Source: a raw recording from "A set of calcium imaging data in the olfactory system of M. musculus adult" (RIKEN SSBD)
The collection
In vivo two-photon GCaMP imaging of the adult mouse olfactory system (sensory neuron cell bodies, their axon terminals in glomeruli, mitral/tufted cells), made to compare activity during nasal airflow and during odors at several dilutions. This is one recording of many, not chosen for what it shows.

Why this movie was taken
It is an odor trial, ethyl hexanoate 1:100 (inferred from the file label) for 12 s, in a living tracheotomized mouse with artificial sniffing, one cycle per 0.6 s (inferred). GCaMP3 reports calcium in mitral/tufted cells, probably dendrites in glomeruli (inferred). Both panels show the same 390 x 24 µm strip. Top: gray fluorescence. Bottom: dF/F against the mean of 48-53 s; black no change, red +30%, yellow +80%, white +150% or more, blue -25%, cyan -50%. There are 284 frames 0.098 s apart, each the mean of 3 scans, covering 48.0-75.9 s of an 81 s recording. Stimulus times were not recorded; onset near 55 s is inferred from other trials of the series, so the end would be near 67 s. The bottom panel is blurred (4 µm), and motion and bleaching are uncorrected.

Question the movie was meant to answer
Does mitral/tufted cell calcium change around the odor exposure and with the sniff cycle, and if so where along the strip and when?

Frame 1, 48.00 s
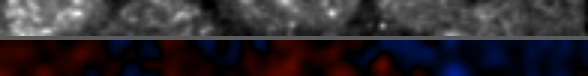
Mitral and tufted cells are the output neurons of the olfactory bulb. Each usually sends one apical dendrite into a single glomerulus, where it branches into a tuft and receives glutamate from sensory axons that share one odorant receptor. Periglomerular and short-axon cells around and between glomeruli shape that drive, largely by inhibition. GCaMP3 in this strip probably fills those tufts: three or four rounded, mottled territories about 60-100 µm wide, a plausible size for mouse glomeruli, are separated by dim gaps where unlabelled juxtaglomerular cells probably lie. The territory at one end is brightest at rest, which could mean more indicator or more labelled dendrite as easily as higher calcium.

Artificial sniffing draws air through the nose every 0.6 s, and in other work airflow alone can drive some glomeruli, through mechanical sensitivity or ambient odor. The test is whether ethyl hexanoate, expected near 55 s, adds to, reshapes or suppresses that activity, and in which glomeruli.

For now the tufts sit near their pre-odor baseline. Calcium signals deviate only weakly, slightly above the mean across much of the brighter half of the strip and slightly below in the dimmer half. That split could reflect sniff phase, slow drift, motion or noise, and one frame cannot separate them.

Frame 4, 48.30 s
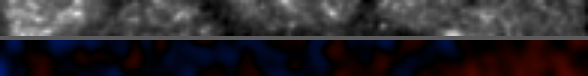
The tufts are still in their pre-odor state, but the weak calcium pattern has reversed within half a sniff cycle. The three glomerular territories in the brighter half rose slightly together at about 48.1 s, then fell to or just below their mean by 48.3 s, while the far part of the dimmer half moved from slightly below its mean to slightly above. The near part of that half, beside the third territory, stays close to its mean and takes no clear side. A reversal this fast makes slow drift an unlikely cause of the opening split.

Airflow-driven input arriving at different sniff phases could produce opposite swings like these. In other work, mitral and tufted cells imaged without odor do peak at different sniff phases [PMC7378796]. Still, the drop is quick for GCaMP3, whose signal usually takes a few hundred milliseconds to decay. A one-frame flash at the strip's edge also suggests slight tissue movement, which could contribute. Sniff coupling would need the same alternation to return every 0.6 s.

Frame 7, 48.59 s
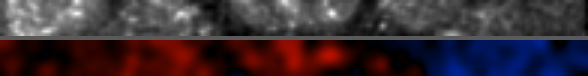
The tufts in the brighter half are taking up calcium again, before any expected odor, about half a second after their previous weak rise. That is close to one 0.6 s sniff and strengthens the case for airflow-driven input. The two middle glomerular territories rise first, by 48.49 s, and the brightest end territory joins by 48.59 s. The third responds most, roughly 20% above its mean in patches, probably where labelled dendrite is densest.

The far part of the dimmer half moves the opposite way, losing its slight elevation and falling to about 8% below its mean, while the near part hardly changes. Because that mean averages over whole sniffs, the dip may be only the trough between responses and need not indicate inhibition. The far part may receive its input at another phase of the sniff. The bright puncta stay in place, so sideways movement is small, but focus shifts tied to breathing remain possible. One near-repeat does not yet establish a rhythm.

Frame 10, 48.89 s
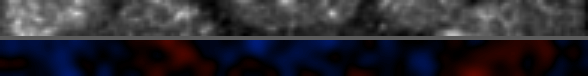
The tufts are leaving the calcium peak of this sniff, and the glomeruli do so at different times. The third territory was already highest at 48.59 s and fades into scattered patches by 48.79 s. The brightest end territory peaks about 0.1 s later, and the second keeps part of its elevation even at 48.89 s, when the other two have dropped below their means. Such staggering could reflect differences in sensory input latency, local inhibition or the mix of mitral and tufted dendrites.

The dimmer half is no longer low by 48.79 s, and its far part is weakly elevated at 48.89 s; the region nearer the third territory is not. This nearly restores the 48.30 s pattern after one 0.6 s cycle, strengthening the case for airflow-driven activity without odor. The staggering argues against a uniform focus shift, but the end territory's drop within 0.1 s is fast for GCaMP3, so uneven tissue movement may still contribute.

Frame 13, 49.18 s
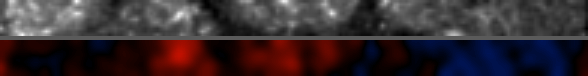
The mitral/tufted tufts are taking up calcium for a third time, still well before the expected odor, and the interval again matches one 0.6 s sniff. The recruitment order also repeats: the two middle glomerular territories rise by 49.08 s while the brightest end territory is still below its mean, and that one recovers only to about its mean or slightly above by 49.18 s. A repeated lag of about 0.1 s suggests glomerulus-specific timing of airflow-driven input, through receptor sensitivity or local inhibition.

The second territory now has the strongest patch, about 25% above its mean around its bright branched dendrites, whereas the third led last time, so response size probably varies between sniffs. The far part of the dimmer half peaks weakly near 48.99 s and is below its mean by 49.18 s, keeping its opposite phase; the near part stays flat. Movement from the mouse's own breathing need not follow the artificial sniff, since it breathes through the trachea, but airflow-linked movement remains possible.

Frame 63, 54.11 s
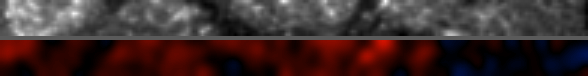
The mitral/tufted tufts are still in their pre-odor rhythm about 5 s on. Calcium in the brighter half dips together at 53.13-53.23 s, peaks at 53.52 s, dips again by 53.72-53.82 s and peaks at 54.11 s. Peaks about 0.6 s apart, still under roughly 30%, with no build-up between them, make sniff-locked airflow drive the leading explanation and show no sign of odor yet.

The third territory again starts rising first, at 53.92 s, while the end territory is still mostly at or below its mean. The second lags this time, so its earlier head start was not fixed. The far part keeps its opposite phase: over the whole baseline its peaks come about 0.24 s after those of the end territory.

The near part of the dimmer half has been almost flat at the sniff rhythm, but it now rises to about 14% and at 53.72 s stays elevated after the brighter tufts have dipped. It is probably a separate glomerulus with little airflow drive and occasional activity of its own. A punctum in the gap beside it has faded since the start, so the focal plane has drifted slightly.

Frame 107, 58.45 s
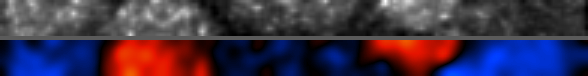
The odor response has begun, and it reverses sign in some glomeruli. Calcium in the near part of the dimmer half jumps from baseline at 55.00 s to about 75% at 55.4 s and 95% at 55.9 s. The second territory reaches about 50% at 55.4 s. The end territory joins them for only three sniffs, with peaks near 25%, 42% and 27%, and from about 57.3 s it is mostly below baseline. The far part rises about 10% twice, then falls through baseline near 56.1 s to about 18-20% low by 57 s. The third does not join at all and sits 5-10% low.

Receptors in the end glomerulus are probably activated too, and the drive is then cut back. Recruited periglomerular and short-axon cells could do this, but in other work suppressed mitral/tufted calcium usually accompanies reduced glutamate input [PMC8059884]. Bleaching would not follow a rise so abruptly.

The near part subsides to about 25-45% by 58 s, while the second stays elevated, swinging between roughly 15% and 45% each sniff. The far part stays low throughout and its sniff rhythm shrinks to about a fifth, as expected if its ongoing drive is removed.

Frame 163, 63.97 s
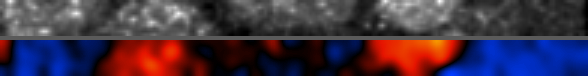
About nine seconds after the inferred odor onset, the mitral/tufted tufts keep the same split between glomeruli, with sniff-locked calcium on top. The second territory and the near part of the dimmer half stay elevated, while the far part remains about 15-20% below baseline through the whole sniff, as sustained inhibition or reduced input would predict. The second, third and end territories peak together near 63.1-63.2 and 63.7-63.8 s. The third now rises about 10% above baseline at its peaks and the end territory recovers almost to baseline, so any suppression there still lets airflow-timed drive through.

The near part sags to about 25% between 58.5 and 60 s, recovers from about 60.6 s in sniff-sized steps, reaches about 90% at 62.6 s, and falls to about 40% by 63.97 s as the second peaks at nearly 50%. That rebound weakens simple receptor adaptation and suggests slowly varying input or inhibition. The puncta lost since the start reappear beside it and in the end territory at about 63.3 s, so the focal plane shifts back, but only after the near part has recovered. Calcium in the far part does not jump with that shift, so focus alone is unlikely to explain its deficit.

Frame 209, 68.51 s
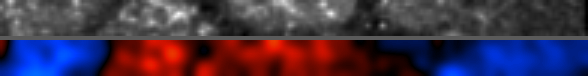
The odor response is ending, and its end pushes the undriven glomeruli in opposite directions. Calcium in the near part of the dimmer half falls from about 50% at 67.13 s to 8% by 67.91 s and sits at or slightly below baseline from 68.2 s. That fits the inferred odor offset near 67 s, with GCaMP3's slow decay. The second territory has already lost its sustained elevation at 67.32 s, perhaps because its receptor is less sensitive or local inhibition cuts it short.

The end territory had been swinging from about 10% low to near baseline with each sniff. Within about a second of the last odor peak it drops to about 25% low and its sniff rhythm nearly vanishes. Bleaching could not do this, and its timing argues for an offset-triggered suppression, by inhibition or loss of excitatory drive. The third instead steps up, peaking 15-19% above baseline each sniff, perhaps through release from odor-driven suppression. The far part is still low but has begun to climb.

Airflow drive therefore survives in some tufts: the second and third dip near 67.62 and 68.21 s and rise near 67.91 and 68.51 s.

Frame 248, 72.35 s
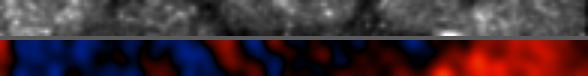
The tufts driven by the odor have returned to about their pre-odor calcium, while those that had been below baseline are recovering. The second territory and near part now sit around baseline, and the third peaks modestly above it. The end territory has climbed from about 25% low to roughly 5-15% low, and its sniff rhythm is returning. The far part has reversed, crossing baseline at about 69.6 s and now swinging between roughly 7% and 20% above it through the whole sniff.

This recovery counts against bleaching as the cause of those deficits and fits release from odor-linked suppression. The far part's overshoot could be post-inhibitory rebound or a delayed off-response; in other work some juxtaglomerular neurons respond specifically to odor offset [PMC3578271]. A very bright structure at its edge, present before odor, dimmed with the far part after onset and rebrightens with it now, so it probably shares the same activity. A focus shift could add to this, but none is needed to explain a gradual rise confined to these dendrites.

Airflow drive continues: the third peaks near 71.46 and 72.06 s, one sniff apart, just when the far part is weakest. Their opposite phases from before the odor have therefore returned.

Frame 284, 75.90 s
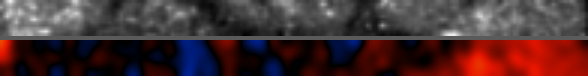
The tufts are back in an airflow-driven rhythm, about nine seconds after the inferred odor offset. The end territory now swings around its pre-odor baseline with its full sniff amplitude, completing its recovery and making bleaching still less likely as the main cause of its earlier deficit. Calcium in the brighter half dips together at 74.82 and 75.41 s, one sniff apart, and is falling again at 75.90 s. The second territory has one larger response, nearly 30% near 73.9 s, then about 19% at 75.1 s and much less in the following sniff, so response size still varies.

The far part stays elevated, swinging between about 10% and 24% and weakest near 75.01 and 75.65 s, when the other tufts are active, so its opposite phase persists. Its elevation has not faded in 3.5 s. That is long for a brief post-inhibitory rebound and fits better a slow off-response or a resetting of its ongoing drive. The dendritic pattern there is the same as before odor, so a lasting focus shift is possible but need not be the main cause. Recovery elsewhere fits released suppression, though it does not show whether inhibition or lost input was responsible.

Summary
Mitral/tufted dendrites collect sensory input glomerulus by glomerulus, and local interneurons can reshape it. Before odor (48-54 s), tufts in the brighter half rose and fell weakly, mostly under 30%, every 0.6 s. Airflow-driven input is the likely cause. The far part of the dimmer half peaked about 0.24 s later, nearly in opposite phase, and the near part was almost flat.

At about 55.1 s the near part rises abruptly, to about 95% at 55.9 s, and the second territory to about 50%. The end territory responds for only three sniffs (up to 42%) and the far part rises about 10% for two; both then fall below baseline, the far part by about 20% from 57 s. The third is slightly low from the start. The near part sags near 58.5-60 s, recovers to about 90% at 62.6 s and collapses between about 67.1 and 68.2 s.

At odor offset the end territory drops to about 25% low and nearly loses its sniff rhythm, while the third steps up. The end territory recovers by about 73 s. The far part crosses baseline near 69.6 s and stays about 10-24% above it.

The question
Largely answered. Calcium clearly changes around the inferred odor, in opposite directions in different glomeruli and again at offset. Three other trials of this odor in the same field repeat the sequence: transient end and far excitation, lasting far-part loss, end-territory drop at offset and far-part overshoot. That makes bleaching or chance focus drift poor explanations, though not movement tied to the odor.

Sniff coupling is well supported but not proven. A 0.6 s rhythm is present before, during and after odor, in all four trials. The far part loses most of its rhythm during odor and the end territory after offset while neighbours keep theirs, which shared movement would not easily produce. Valve times, sniff phase and a no-odor trial are missing.

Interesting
1. The end territory is excited for three sniffs, then falls below baseline, then drops further when the odor stops. Inhibition recruited by the driven glomeruli could do this, but suppressed mitral/tufted calcium usually accompanies reduced glutamate input in other work [PMC8059884]. Confidence is high for the pattern and low for the cause. Imaging glutamate and calcium in the same glomeruli, or blocking GABA receptors locally, would separate them.

2. The far part is suppressed by odor and then overshoots for at least 6 s. This could be a slow off-response, rebound or reset of ongoing drive. Confidence is moderate to high for the pattern and low for the cause. Varying odor duration, with a structural red label and longer recording, would test whether the overshoot follows offset.

3. The far part opposes the brighter half's sniff phase before and after odor. Mitral and tufted cells peak at different sniff phases without odor [PMC7378796], so the cell types labelled there may differ, or input or inhibition may arrive later. Confidence is high for the pattern and low for the cause. Changing sniff rate, stopping airflow and recording sniff phase would distinguish these.

The near part's sag and return is less certain as an odor effect: its initial decline repeats across trials, but the time of recovery does not.

